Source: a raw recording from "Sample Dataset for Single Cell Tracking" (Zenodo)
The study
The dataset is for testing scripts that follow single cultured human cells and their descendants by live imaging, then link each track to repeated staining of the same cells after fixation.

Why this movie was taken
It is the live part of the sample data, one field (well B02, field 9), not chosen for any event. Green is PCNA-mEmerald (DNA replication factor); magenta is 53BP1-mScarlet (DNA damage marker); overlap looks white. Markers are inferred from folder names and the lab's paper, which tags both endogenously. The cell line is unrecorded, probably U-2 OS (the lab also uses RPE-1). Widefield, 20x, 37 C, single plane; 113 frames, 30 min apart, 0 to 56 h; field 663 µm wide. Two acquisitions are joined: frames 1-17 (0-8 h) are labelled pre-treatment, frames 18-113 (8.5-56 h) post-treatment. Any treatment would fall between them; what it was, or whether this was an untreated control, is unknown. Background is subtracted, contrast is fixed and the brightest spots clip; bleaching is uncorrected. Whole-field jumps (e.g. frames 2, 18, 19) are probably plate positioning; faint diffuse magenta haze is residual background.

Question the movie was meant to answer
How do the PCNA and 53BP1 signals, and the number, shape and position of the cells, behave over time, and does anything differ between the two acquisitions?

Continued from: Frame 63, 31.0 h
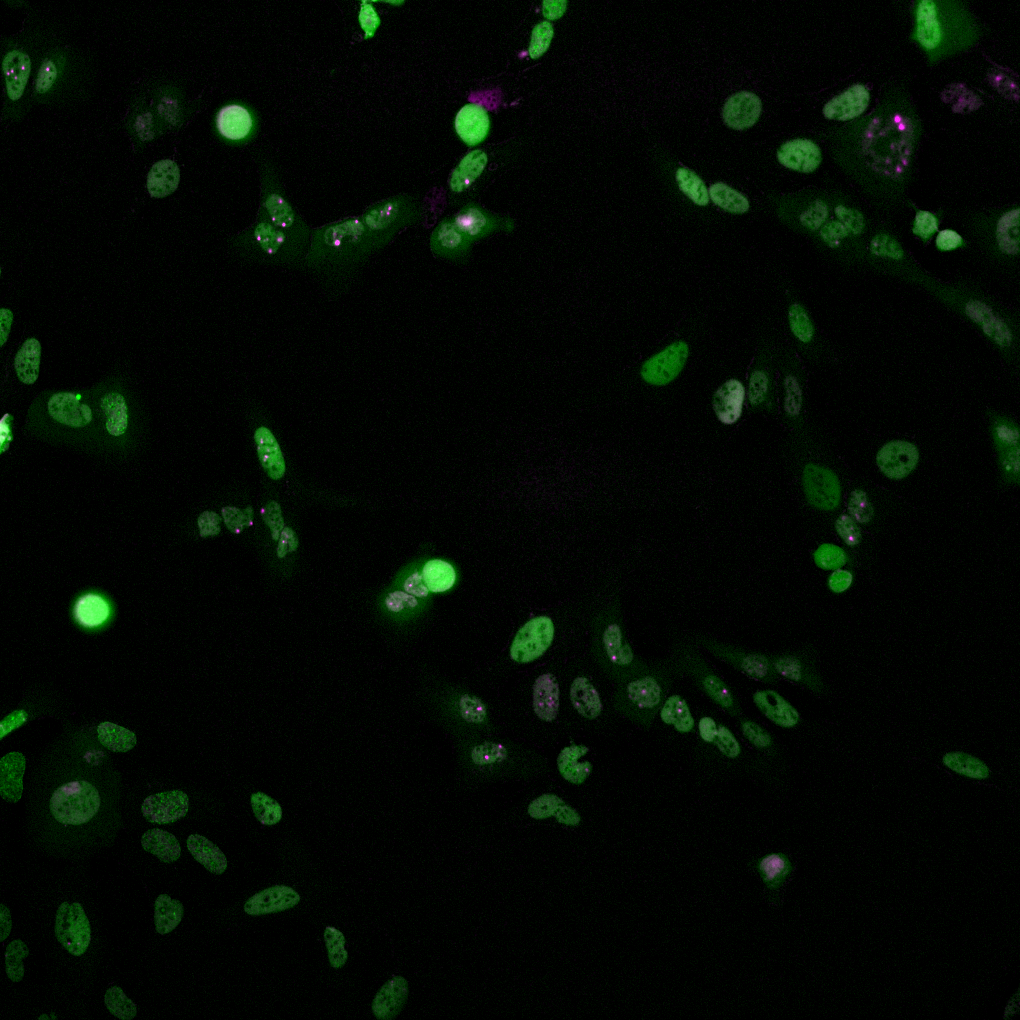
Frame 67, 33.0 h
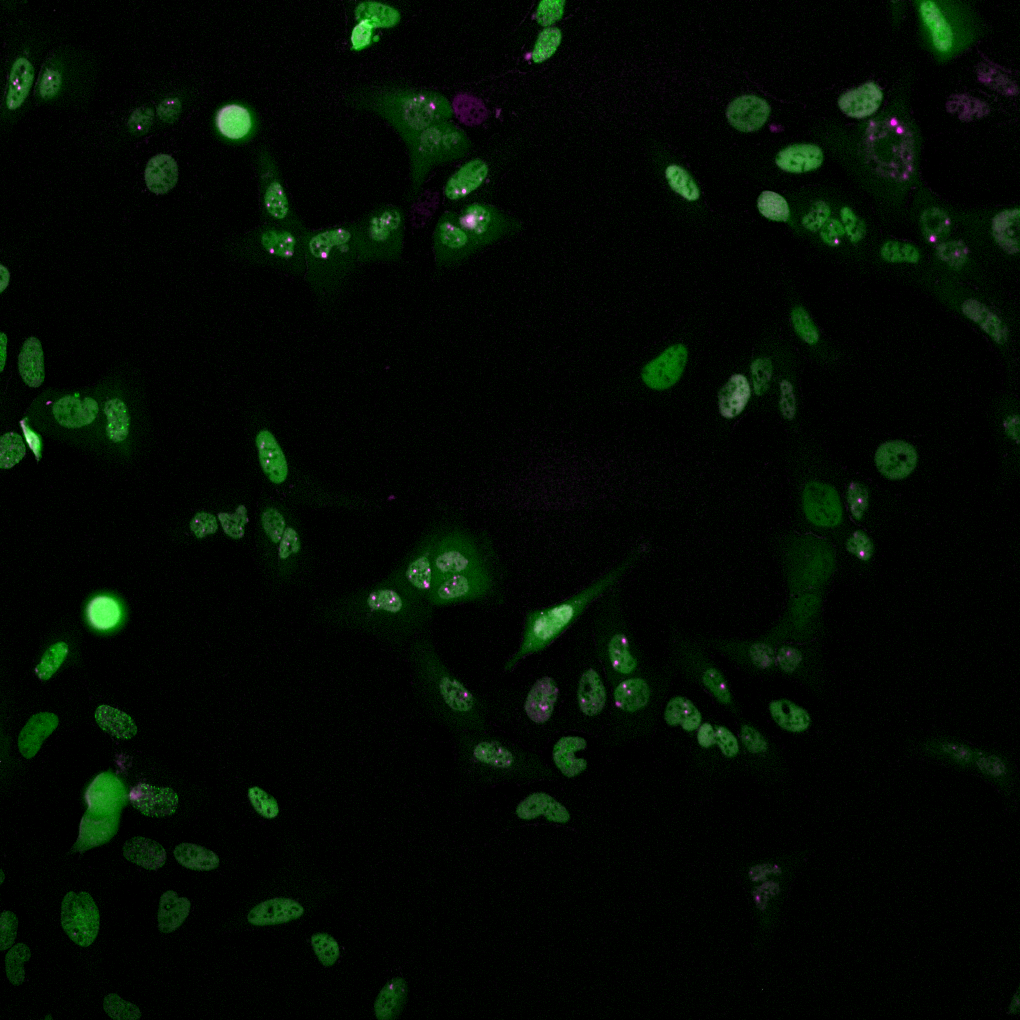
Division and replication continue together. A left-edge nucleus runs through the end of S phase: its fine PCNA foci coarsen by 32 h, become a few bright spots at 32.5 h and are smooth by 33 h, so clamps have probably left the last replication sites as G2 begins.

The second central sister and the top round cell each divide by 31.5 h, and a lower-right cell rounds and forms two daughters between 31.5 and 32 h. Several newborns gain 53BP1 foci by 33 h, but a spread right-hand pair shows none. The small lower-right cell that pinched at 30.5 h shows two nuclei from 31.5 h, with foci by 33 h, so it is either a daughter pair or binucleate.

The large lower-left cell contracts at 32.5 h as PCNA fills it, then pinches at 33 h, consistent with mitosis followed by cytokinesis. Its 53BP1-channel patch now abuts a neighbouring nucleus, so is probably debris. A lower-central cell turns spindle-shaped with cytoplasmic PCNA, probably entering mitosis.

Two round cells, upper-left and left, remain undivided.

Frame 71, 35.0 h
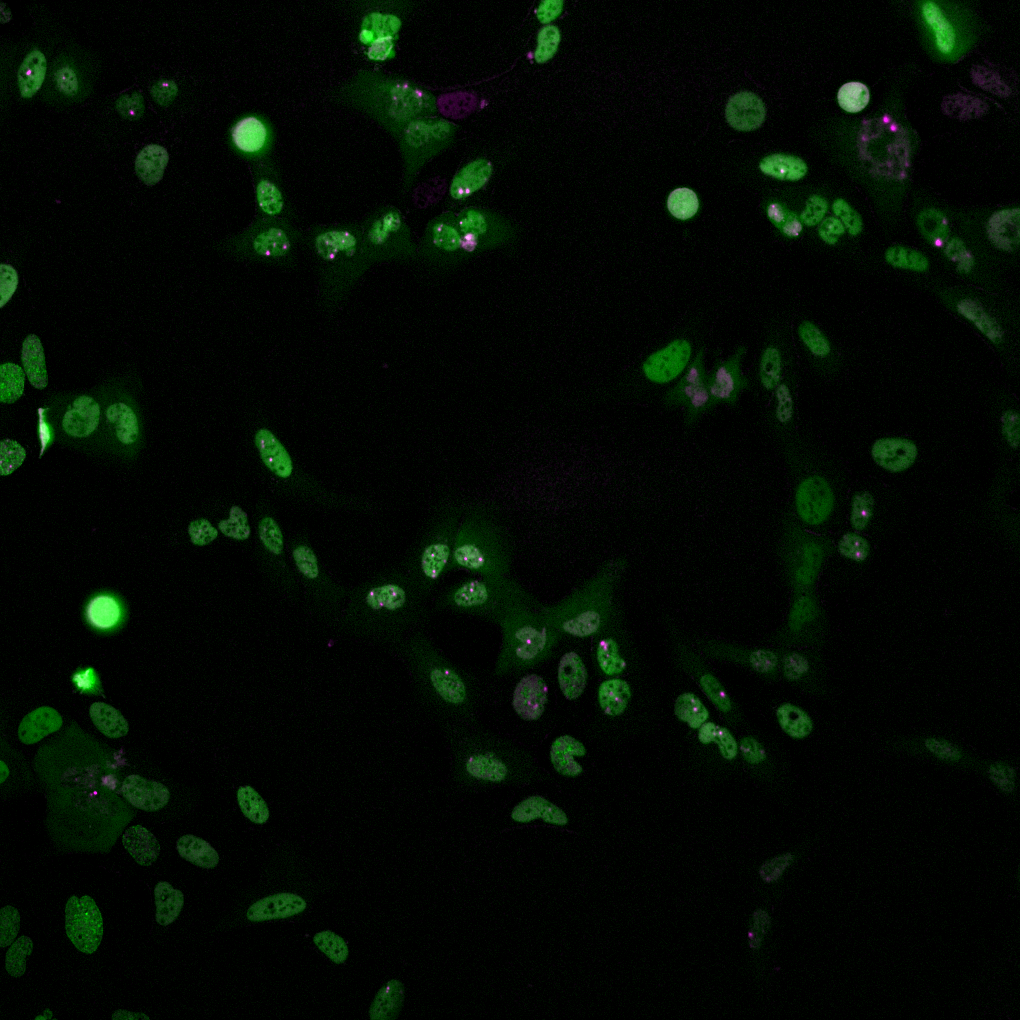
Cells keep passing quickly through mitosis. The spindle-shaped lower-central cell rounds at 33.5 h and is two spreading daughters by 34 h; one right-hand cell divides by 34.5 h and another, round at 34 h, by 35 h. Two more upper-right cells are newly round. The upper-left and left round cells stay undivided, the former now for 12 h.

The pinched lower-left giant flattens by 33.5 h into two broad halves, each with its own PCNA-poor, 53BP1-bearing nuclear region, and the constriction between them persists through 35 h. Cytokinesis therefore probably holds, although the two nuclear regions lie so close that they can look like one. PCNA remains largely cytoplasmic, as in other newborns.

Nearby, one lower-left nucleus loses its fine PCNA foci by 34 h; its neighbour's coarsen, dwindle and vanish by 35 h, consistent with S-phase exit. Another nucleus, with PCNA foci at 33.5 h, collapses into bright fragments by 34 h, probably apoptosis during S phase. The top nucleus looks multilobed because bright remains of a dead cell lie across it.

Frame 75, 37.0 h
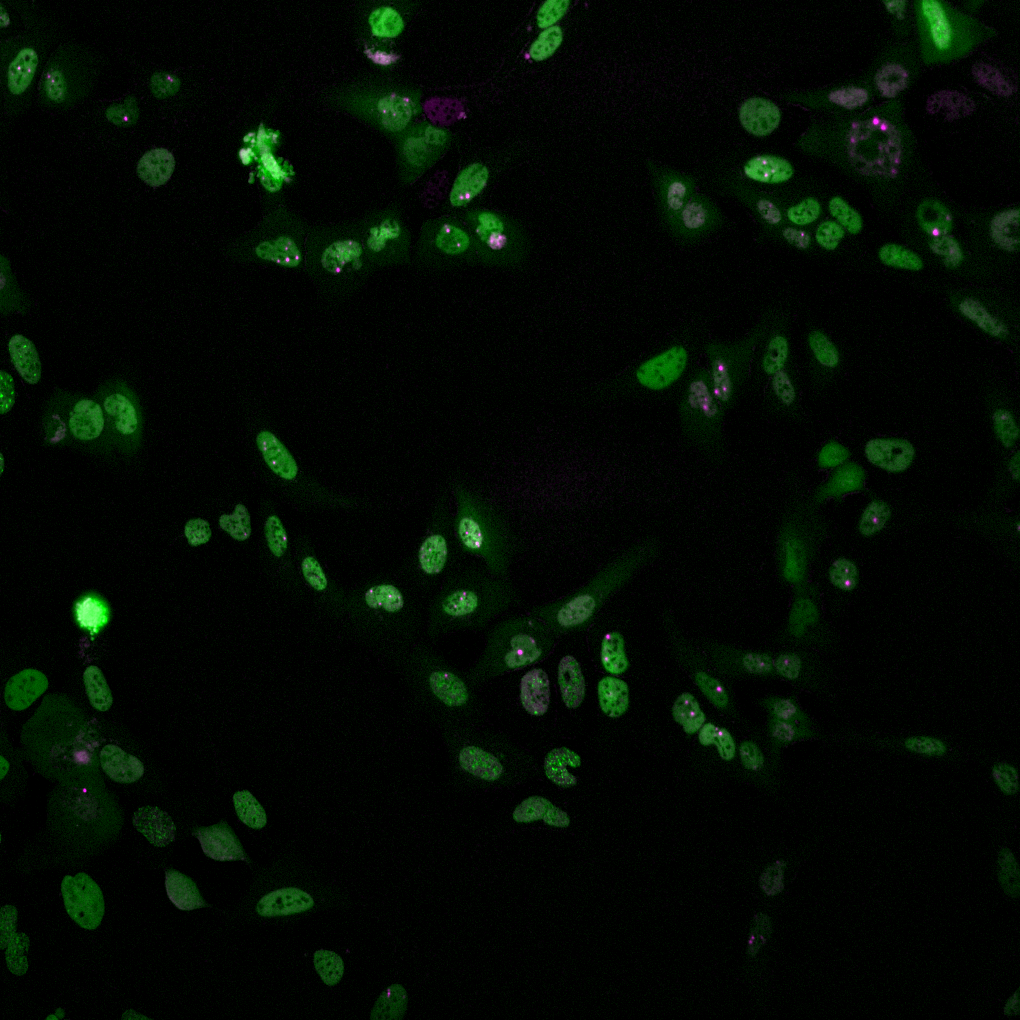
The upper-left round cell's long arrest ends in death: it is still a smooth sphere at 35.5 h, breaks into bright blebs by 36 h and is ragged remains by 37 h. After about 13 h round without dividing, this is probably death from mitotic arrest. The left round cell frays at its edge at 37 h and may be following. Two already collapsed left-side cells abruptly lose PCNA, probably through membrane rupture, leaving faint 53BP1-channel residue; the dead body over the top nucleus does the same between 35 and 35.5 h, uncovering one rounded, intact nucleus.

Healthy cells still divide quickly. The two upper-right round cells split by 35.5 and 36 h, and their daughters show 53BP1 signal early. Two right-hand cells round at 36 h and each forms a pair by 37 h. Two lower-left neighbours, probably sisters, fill with PCNA together at 37 h, consistent with mitotic entry.

A lower-left nucleus and a left-edge nucleus lose coarse PCNA foci by 37 h, ending S phase, while the indented lower-central nucleus gains them.

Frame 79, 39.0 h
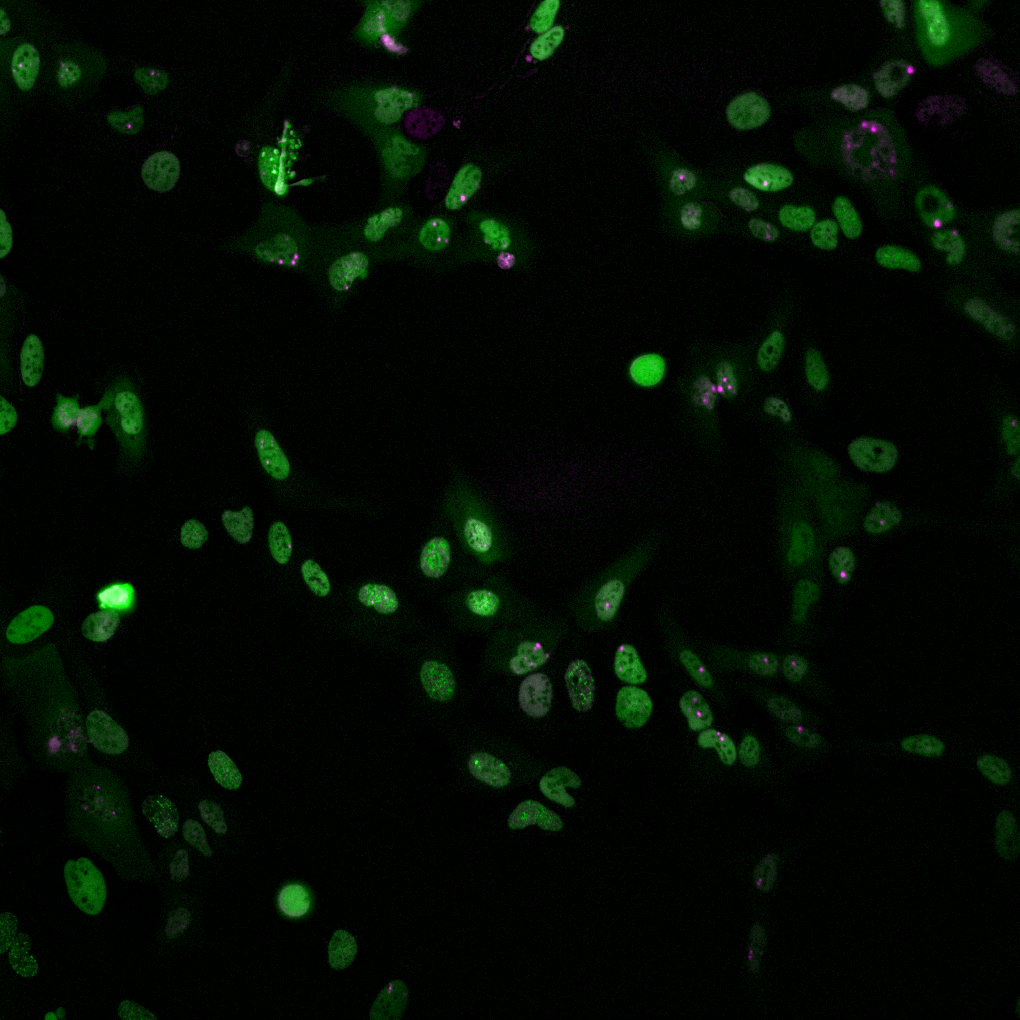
The culture keeps driving cells through mitosis in about an hour. The two PCNA-filled lower-left neighbours have become four cells by 37.5 h, and their weak-PCNA nuclei show no prominent 53BP1 foci by 39 h. A left-centre nucleus, still interphase at 38 h, is round at 38.5 h and two joined, blebbing cells at 39 h, consistent with cytokinesis. It belongs to the pair from the 7.5 h division, and its partner stays in interphase; nuclei sharing one cytoplasm would be expected to enter mitosis together, so the pair are probably separate cells. The top cell stays round for at least an hour, then appears to be dividing at 39 h. A lower-left and a right-centre cell have newly rounded.

The lower-central indented nucleus loses its coarse PCNA foci by about 38 h, probably completing S phase, while its neighbour gains fine foci, so the two replicate out of step.

The left round cell blebs at 37.5 h, extends pointed processes, then compacts without dividing. It could be dying or slipping out of mitosis, so simple fragmentation is not yet supported.

Beside the upper-left row, the 53BP1-channel remnant that had lain over a nucleus separates from it, confirming that the patch was debris rather than damage in that nucleus.

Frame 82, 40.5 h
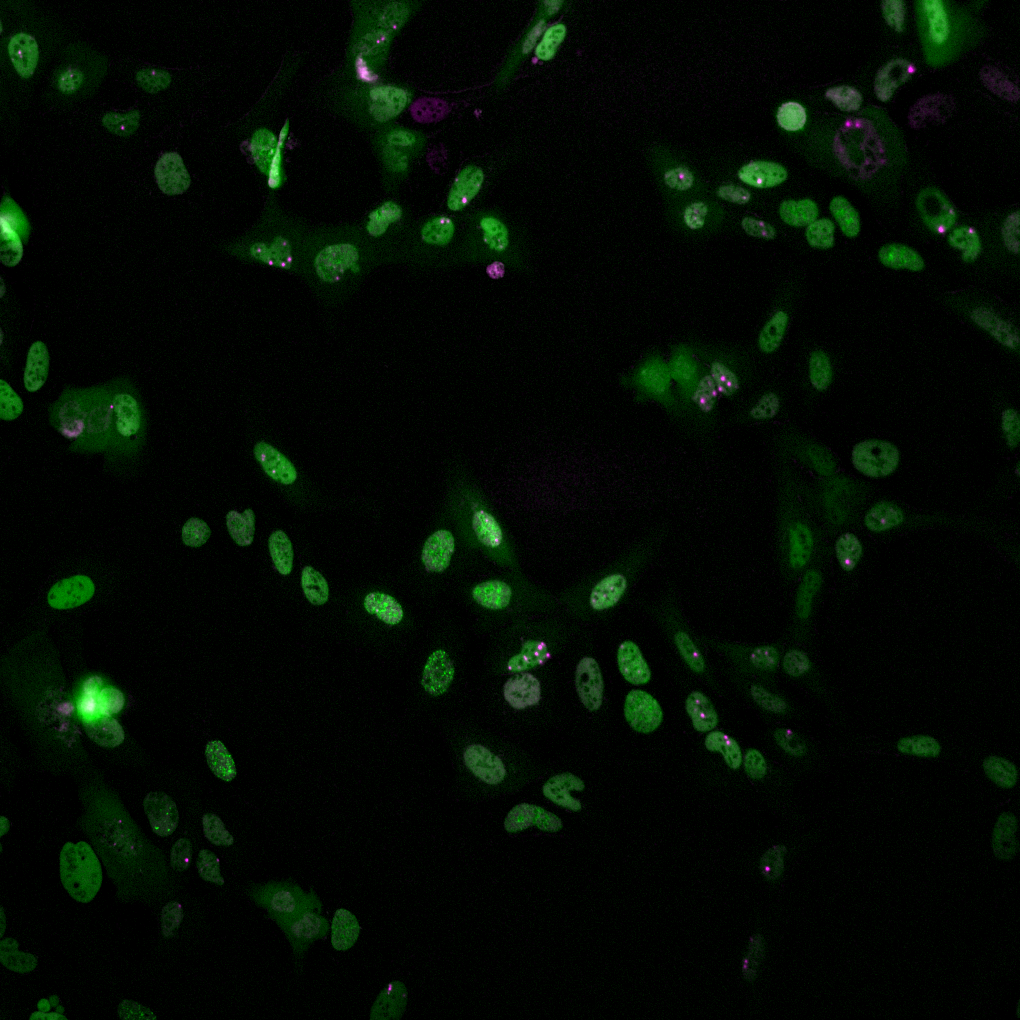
Mitosis still completes normally in most cells. The lower-left round cell is two cells by 39.5 h, and both flatten by 40.5 h with weak nuclear PCNA and much in the cytoplasm. The right-centre cell stays round until 40 h, then forms two lobes at 40.5 h. A top nucleus rounds by 39.5 h and probably divides by 40.5 h, while a 53BP1-rich upper-right cell rounds by 40 h, consistent with mitotic entry. The left-centre pair that was joined and blebbing at 39 h now looks like one spread cell with an irregular nucleus, so its cytokinesis may have failed.

One of the lower-left newborns gains a bright 53BP1 focus by 40 h, more than two hours after birth, so G1 bodies can appear late. An indented lower-central nucleus, born at 34 h, gathers several 53BP1 foci by 39–40.5 h while its PCNA rises without replication foci, so these too are probably late G1 bodies. Its neighbours sharpen their PCNA foci, while two others become smooth, probably leaving S phase.

The left compact cell settles onto a neighbour whose interphase nucleus disappears from view by 40 h; the bright mass is round then and three-lobed at 40.5 h. The neighbour may be dividing beneath a dying cell.

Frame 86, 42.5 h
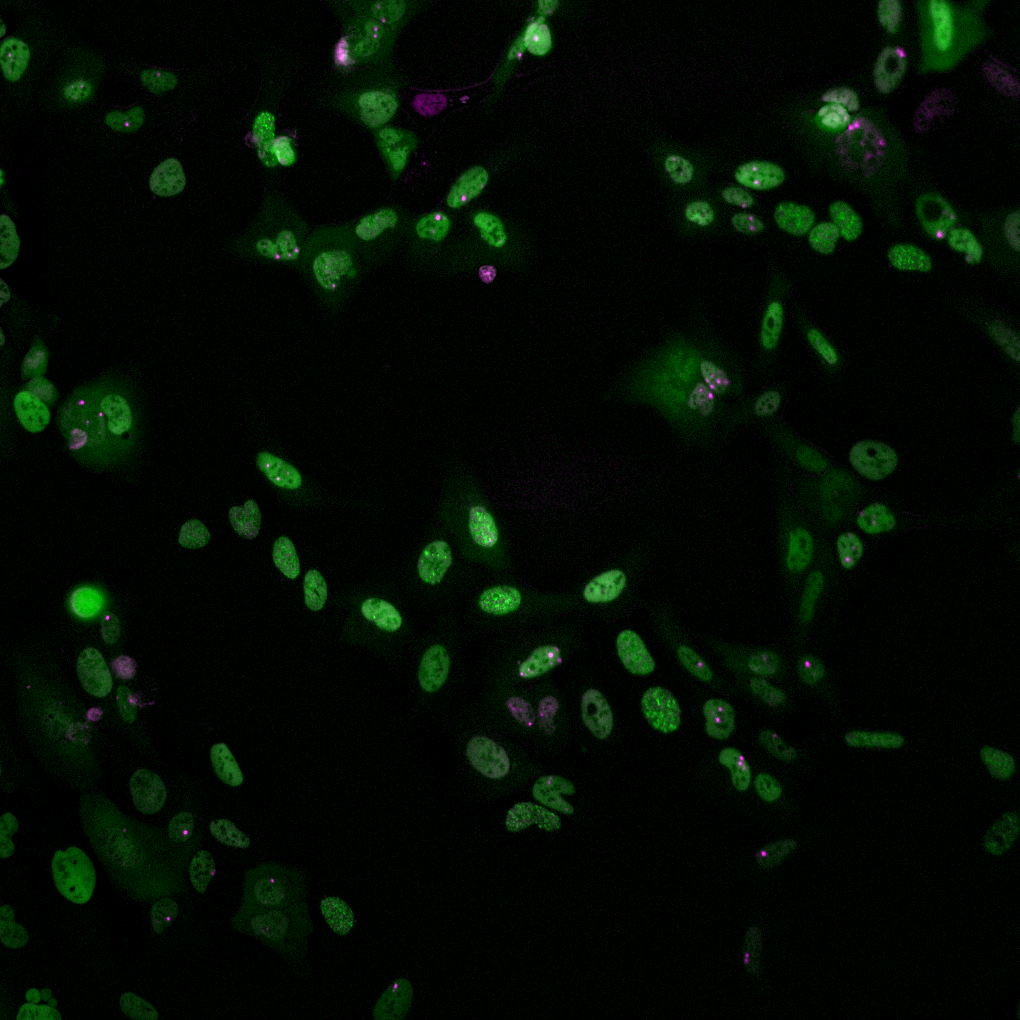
Several cells finish replication almost together. Three left-centre and lower-left nuclei lose their last PCNA foci at about 41.5, 42 and 42.5 h, each after the foci dwindle to a few, so clamps have probably unloaded as G2 begins. A neighbour's foci coarsen instead, and a lower-central nucleus gains distinct ones. The indented nucleus still carries 53BP1 foci at 42.5 h, about 8 h after birth, as its PCNA continues to rise.

A lower-central cell releases PCNA from its nucleus at 41 h and has two 53BP1-rich nuclei by 42 h. A left-edge cell rounds by 41.5 h and is two cells by 42.5 h; a left cell and a top cell are newly round at 42 h, consistent with mitosis. The upper-right cell that rounded by 40 h is still round, unusually long for this culture.

The left compact cell abruptly loses PCNA between 41 and 41.5 h, leaving a 53BP1-channel remnant, which supports death by rupture. The two small weak-PCNA nuclei uncovered beside it are probably daughters of the neighbour it had covered.

The right-centre cell that furrowed at 40.5 h now spreads as one broad cytoplasm, next to two nuclei with 53BP1 foci, so it is possibly a single binucleate cell.

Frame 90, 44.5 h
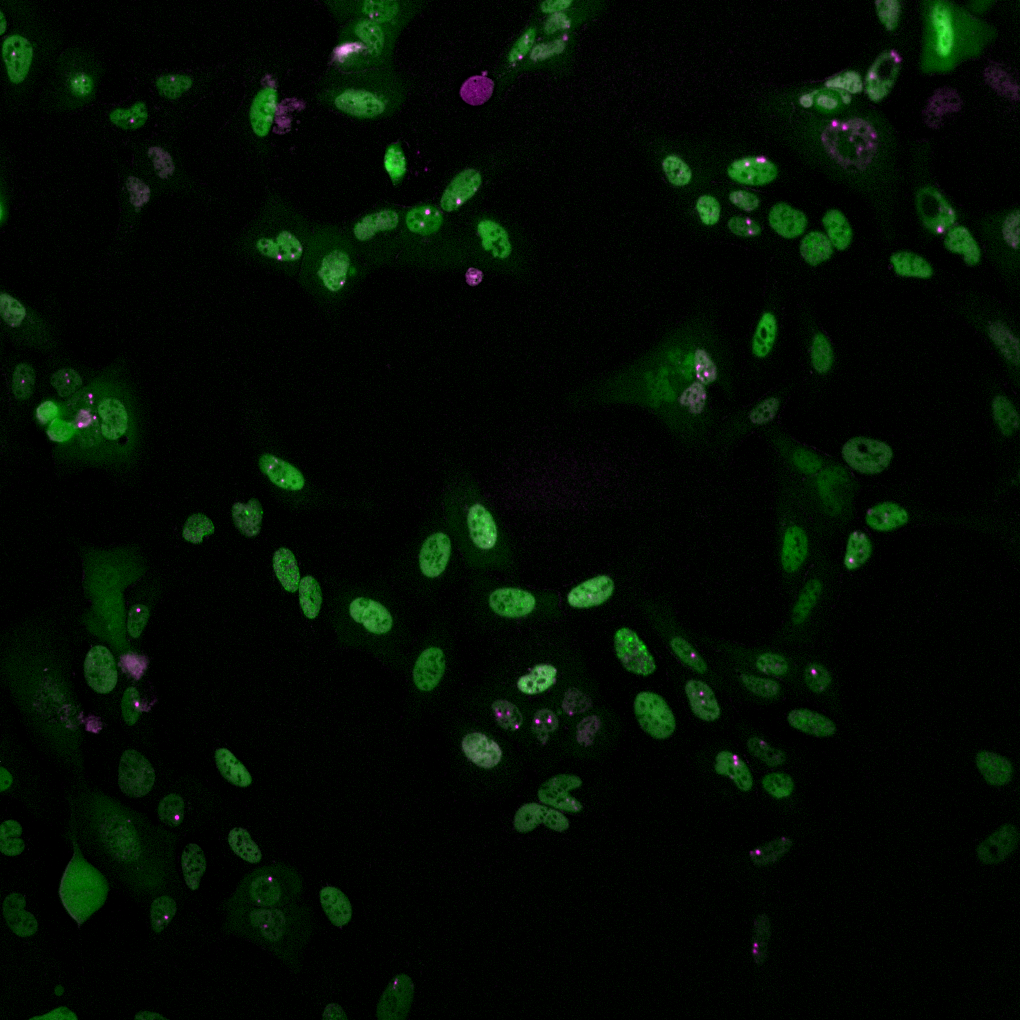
Most cells still divide within one to two hours. An upper-left nucleus, smooth at 42.5 h, compacts at 43 h and rounds by 43.5 h, giving two weak-PCNA daughters by 44 h. Its PCNA had shown no replication foci since about 12.5 h, so it probably spent some 30 h in G2, against 5.5–6 h in the central sisters. A lower-central cell releases PCNA at 43 h and has two nuclei by 44 h. A left-edge cell follows, round at 44 h and two cells at 44.5 h. A large lower-left cell fills with PCNA and the 53BP1-rich, PCNA-poor top cell rounds, both consistent with mitotic entry. The left round cell divides unevenly into view at 43.5 h, one part spread and one still round, then both spread with PCNA through the cytoplasm.

The upper-right cell, round for about 2.5 h, reappears from 43 h as a round, textured body set among small nuclear lobes, so it either divided abnormally or was taken into its neighbour.

An upper-left cell with an irregular nucleus collapses into bright, ragged material by 43 h, probably dying. Nearby, a compact PCNA-bright body disappears beside 53BP1-channel residue, suggesting rupture.

Several lower-central nuclei exchange foci for smooth PCNA, probably entering G2, while a neighbour develops coarse foci. The 53BP1-rich newborns there now carry distinct foci, consistent with G1 bodies.

